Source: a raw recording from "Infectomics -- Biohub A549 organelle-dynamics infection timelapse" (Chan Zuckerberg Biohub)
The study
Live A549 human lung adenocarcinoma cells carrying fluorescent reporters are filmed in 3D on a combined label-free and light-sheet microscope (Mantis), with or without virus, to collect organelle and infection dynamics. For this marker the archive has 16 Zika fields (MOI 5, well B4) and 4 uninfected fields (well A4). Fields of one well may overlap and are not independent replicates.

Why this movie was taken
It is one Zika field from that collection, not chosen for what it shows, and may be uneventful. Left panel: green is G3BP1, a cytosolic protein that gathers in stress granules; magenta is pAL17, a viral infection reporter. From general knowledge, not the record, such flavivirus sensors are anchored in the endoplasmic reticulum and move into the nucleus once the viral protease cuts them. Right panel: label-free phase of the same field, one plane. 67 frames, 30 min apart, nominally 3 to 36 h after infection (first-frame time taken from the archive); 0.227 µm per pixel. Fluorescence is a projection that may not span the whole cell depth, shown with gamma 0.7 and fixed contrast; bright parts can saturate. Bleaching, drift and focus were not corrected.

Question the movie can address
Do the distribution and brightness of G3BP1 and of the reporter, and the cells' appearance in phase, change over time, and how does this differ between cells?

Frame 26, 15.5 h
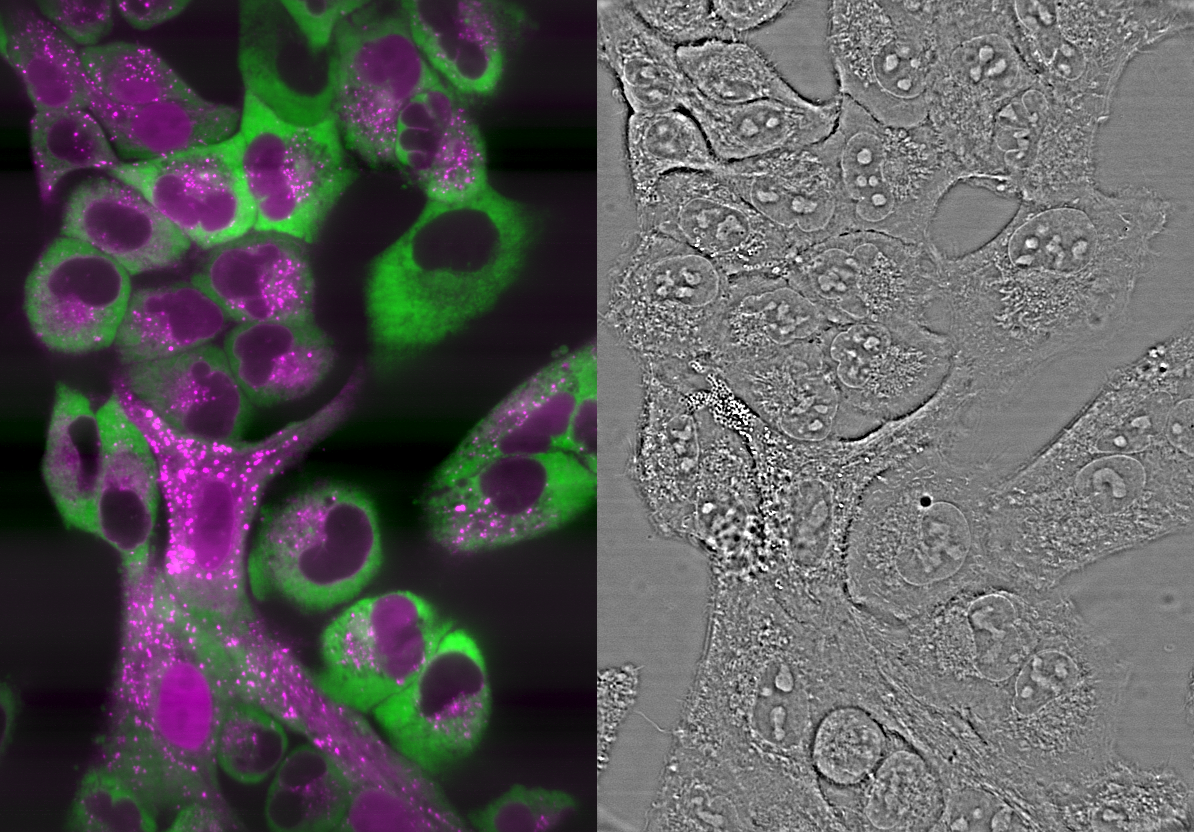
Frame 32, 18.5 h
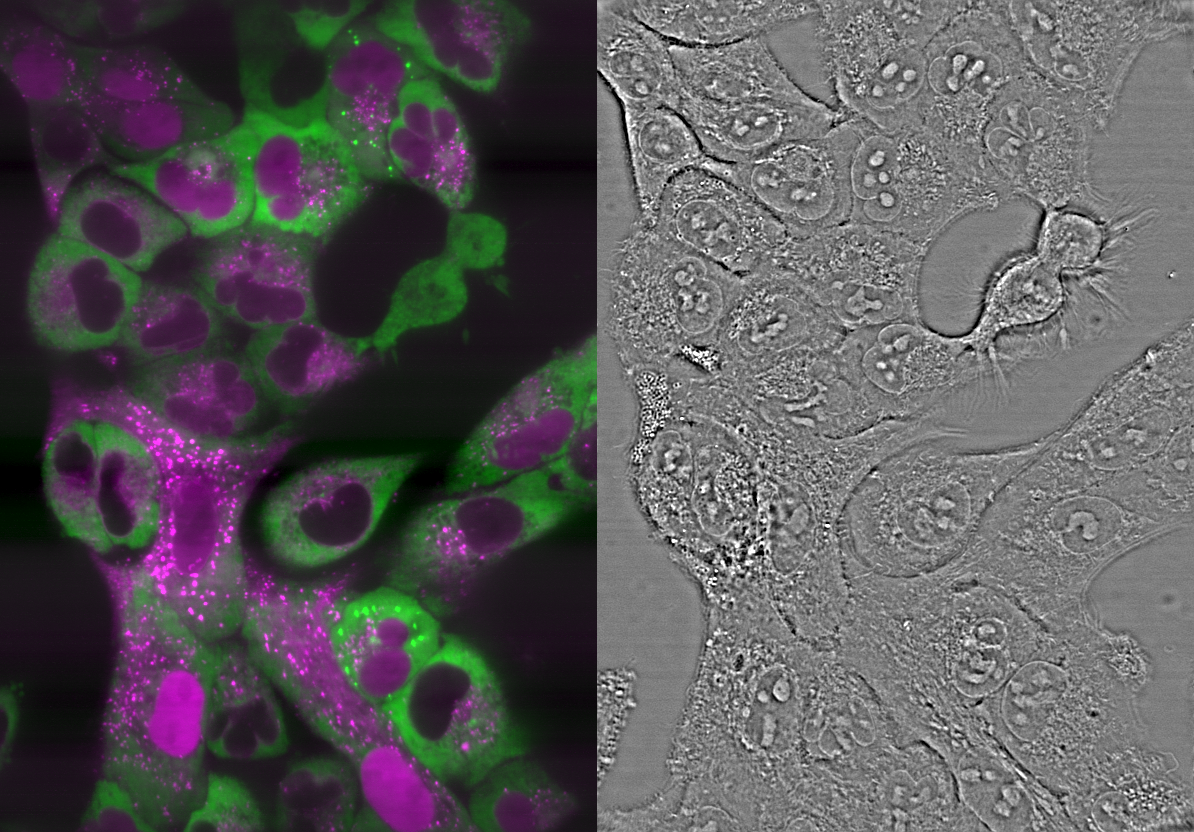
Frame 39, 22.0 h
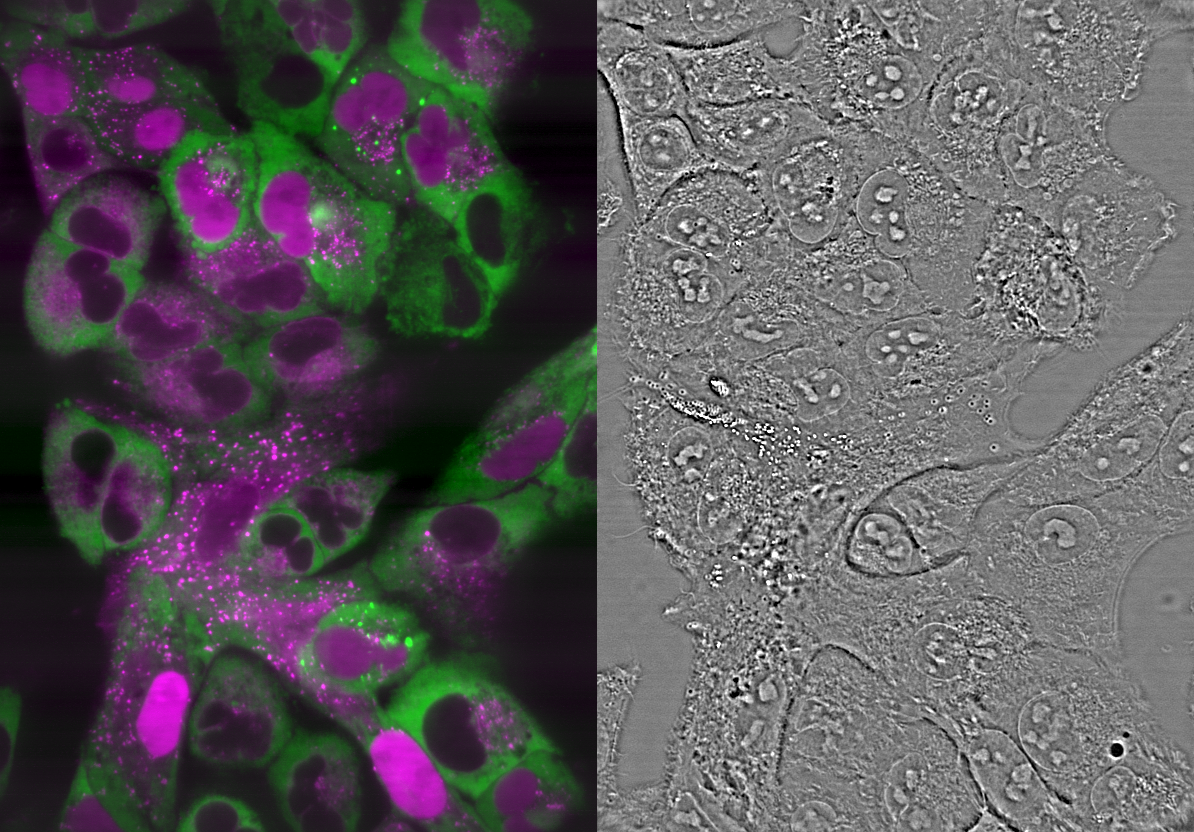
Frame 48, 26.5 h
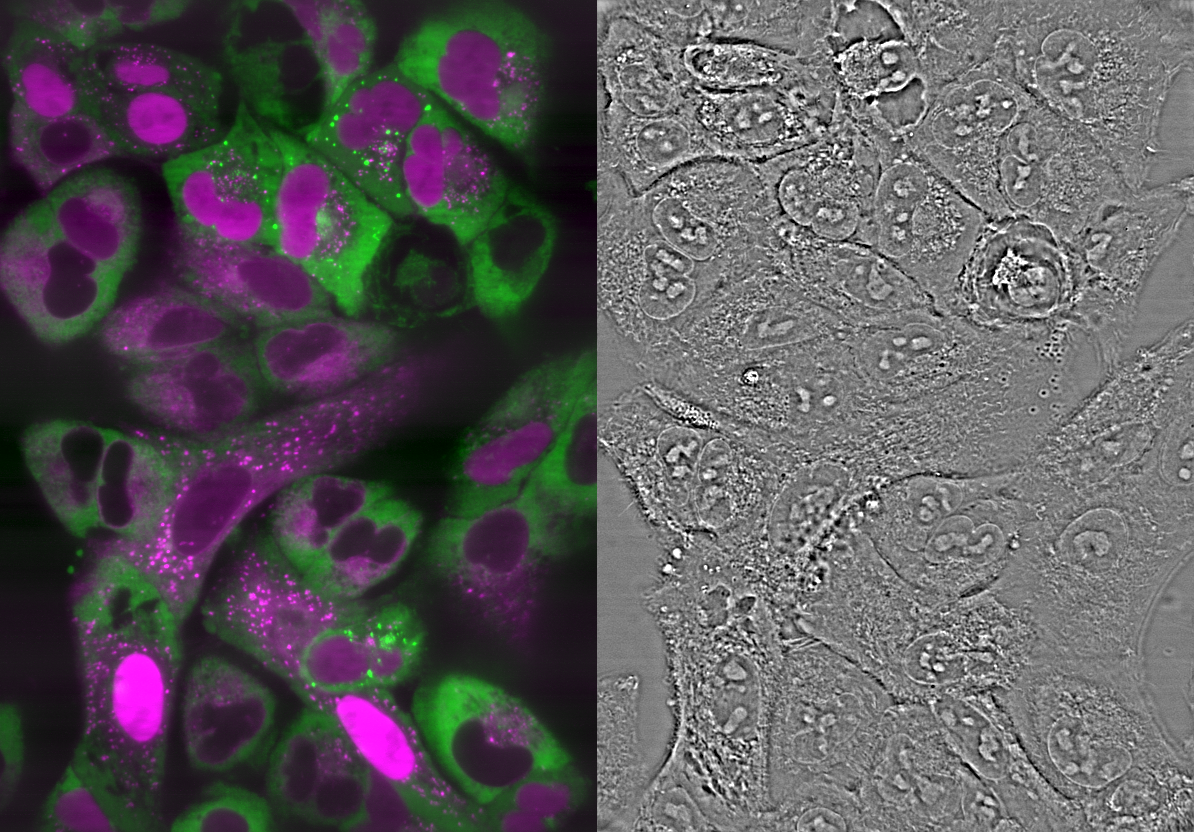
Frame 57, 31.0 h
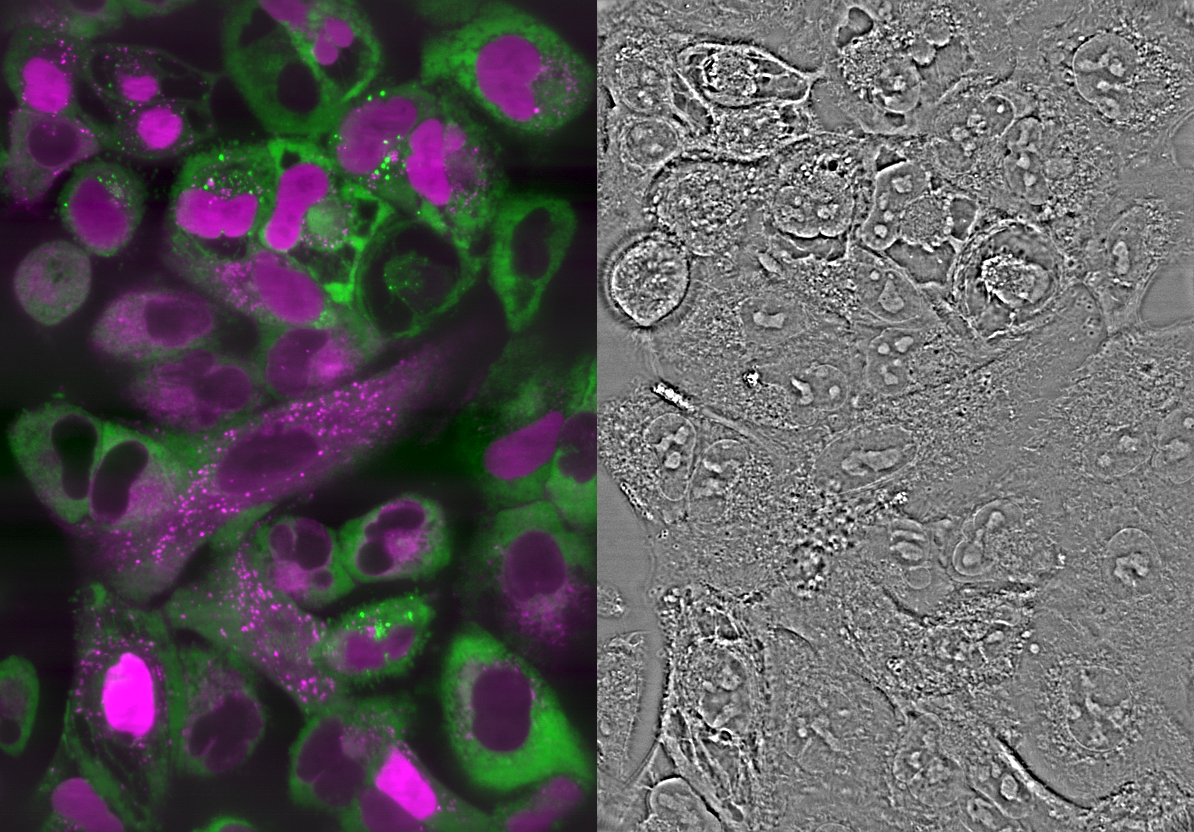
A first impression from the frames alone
Juxtanuclear G3BP1 patch and scattered foci may be alternative states of one pool. Seen: in the lower cell a G3BP1- and pAL17-rich patch brightens at about 16 to 17 h and fades as discrete foci surround the nucleus by 18.5 h. In the upper pair, the left cell ends with many foci and no obvious compact patch, whereas the right cell keeps a large rounded G3BP1-containing patch from about 21 h to near the end and has fewer clear foci. Known: in other studies G3BP1 can associate with Zika RNA sites as well as form stress granules. Inference: G3BP1 held at a viral site may delay granules, and its release may allow them. Three cells cannot establish this, and crowding of cytoplasm in the indentation could mimic a patch.

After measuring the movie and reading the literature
G3BP1 patch and granules can share one cell
In five Zika-exposed lung cells picked by eye and followed over time, the stress-granule protein G3BP1 formed both a patch or cluster beside the nucleus and scattered dots; all five showed both at once at some time, though three also had periods with mainly one of them, so a strict either/or does not hold and the cause is untested.

The question is whether a juxtanuclear G3BP1 patch and scattered foci are alternative states of one pool, with a viral site holding G3BP1 back from granules. The tests that would decide it, costaining for viral RNA or protease, FRAP and an inert cytosolic marker, cannot be run here, and my automatic population test failed because it missed patches visible by eye.

The structures are real. In the lower cell a patch nearly doubles in G3BP1 between 15.5 and 16.5 h, stays high to 17.5 h and is lost by 18 h, while the reporter at that spot is flat (pictures). In the upper right cell a patch appears near 21 h at two to three times the neighbouring zone, against 1.3 to 1.4 times for the reporter, and weakens late. Some pixels saturate at peaks.

Strict alternation does not hold: patch or cluster and foci coexisted at some time in 5 of 5 cells followed, chosen by eye. In the lower cell foci rose with the patch, and when the patch went their content also fell. Outline error exceeds the patch's content, so where its G3BP1 went is unknown. Other facts favour the first reader: 3 of 5 cells had phases dominated by one form, and in 2 of the 3 with a resolved onset the patch or ring came first. One cell ran the other way, foci giving way to a bright patch as it became vacuolated. A loose exchange therefore remains possible; release of G3BP1 as the cause of granules is not supported by the single loss measured.

Foci accompany infection: they rise in 4 of 4 Zika fields and stay flat in 2 of 2 controls, but each condition is one well. Absence of patches in controls is by eye only.

Projection could add apparent overlap, by stacking a focus above a patch, and movement out of its depth could mimic patch loss. Display saturation flattens peaks. Thirty-minute sampling hides fast order. Neither projection nor scaling readily explains G3BP1 changing against a flat reporter, but the reporter is not a cytosolic control.

The ordinary reading, inferred, is G3BP1 at the perinuclear viral compartment, as fixed-cell colocalisation with double-stranded RNA suggests (PMC6613768), plus stress granules as seen in West Nile-infected A549 (PMC13288479). Granule clusters or RNase L bodies (PMC10830107) are not excluded. What is left as new is only the live order of events in a few cells.

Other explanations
1. Viral site holds G3BP1 and its release makes granules. Against: in the one patch loss measured (1 of 1) outside-foci content fell, 246 to 150, and foci had risen with the patch. For: in 2 of 3 cells with a resolved onset the patch or ring came first, and in 3 of 5 there were one-form phases. Exchange via diffuse G3BP1 is untested. About 15%.

2. Crowding, thickness or focus as the main cause. Against: pAL17 flat in the lower cell and only 1.3-1.4 in the upper right. For: pAL17 is not a cytosolic control; cells shrink late; projection depth is unknown. About 15%.

3. Patch is a cluster or large fused granule. For: fine foci inside patches. Against: smooth early patch in the upper right cell. About 30% for the lower cell.

4. Foci are RNase L-dependent bodies, which PMC10830107 describes in A549 given dsRNA. Untested; about 25%.

5. Collapse of dying cells concentrates G3BP1. Plausible in vacuolated, shrunken cells (field_B_4_002002 f52-67; upper pair after f50); does not easily explain onset at 15-22 h.

Rivals overlap and probabilities need not sum to one.

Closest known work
NEAREST: PMC6613768 (opened, passages): fixed ZIKV-infected cells show strong G3BP1-dsRNA colocalisation (its Fig. 5A) and G3BP1 in replication complexes; proposes sequestration of granule proteins. Left as new: only the live order of patch and foci in individual cells.

PMC13288479 (opened, passages): ZIKV and WNV replication sites cluster at one side of the nucleus in A549; p-eIF2α in 30-40% of infected cells; G3BP1 granules in ~30% of WNV-infected cells at 24 h (Fig. 2J, with dsRNA and NS3). Fixed cells; granule count is for WNV.

PMC10830107 (opened, passages): ZIKV granules in RNase L-knockout A549; G3BP1-dependent viral RNA condensation correlates with disrupted replication organelles. Not a live sequence as far as read.

PMC10754076 (opened, passages): live imaging of perinuclear flavivirus replication compartments; no G3BP passage surfaced.

PMC5531678 (opened, passages): ZIKV in Vero does not induce granules and moves TIAR to viral RNA sites; differs from the foci here.

PMC5225315, PMC11236161, PMC5066959: abstracts only, not opened.

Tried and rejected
Automatic per-nucleus scoring in 4 Zika and 2 control fields: patch-foci correlations 0.09 to 0.66, never negative, but patch score was the same in Zika and control (medians about 1.5) and missed the known upper-right patch (1.9 against threshold 2.23). No use is made of it as evidence. A check returned no output. The foci threshold in a check also counts texture (6-9 peaks before onset). Local-annulus ratios are noisy because the organelle zone excludes G3BP1, so absolute values with pAL17 at the same spot were used. Mass balance cannot resolve where the lost patch went.

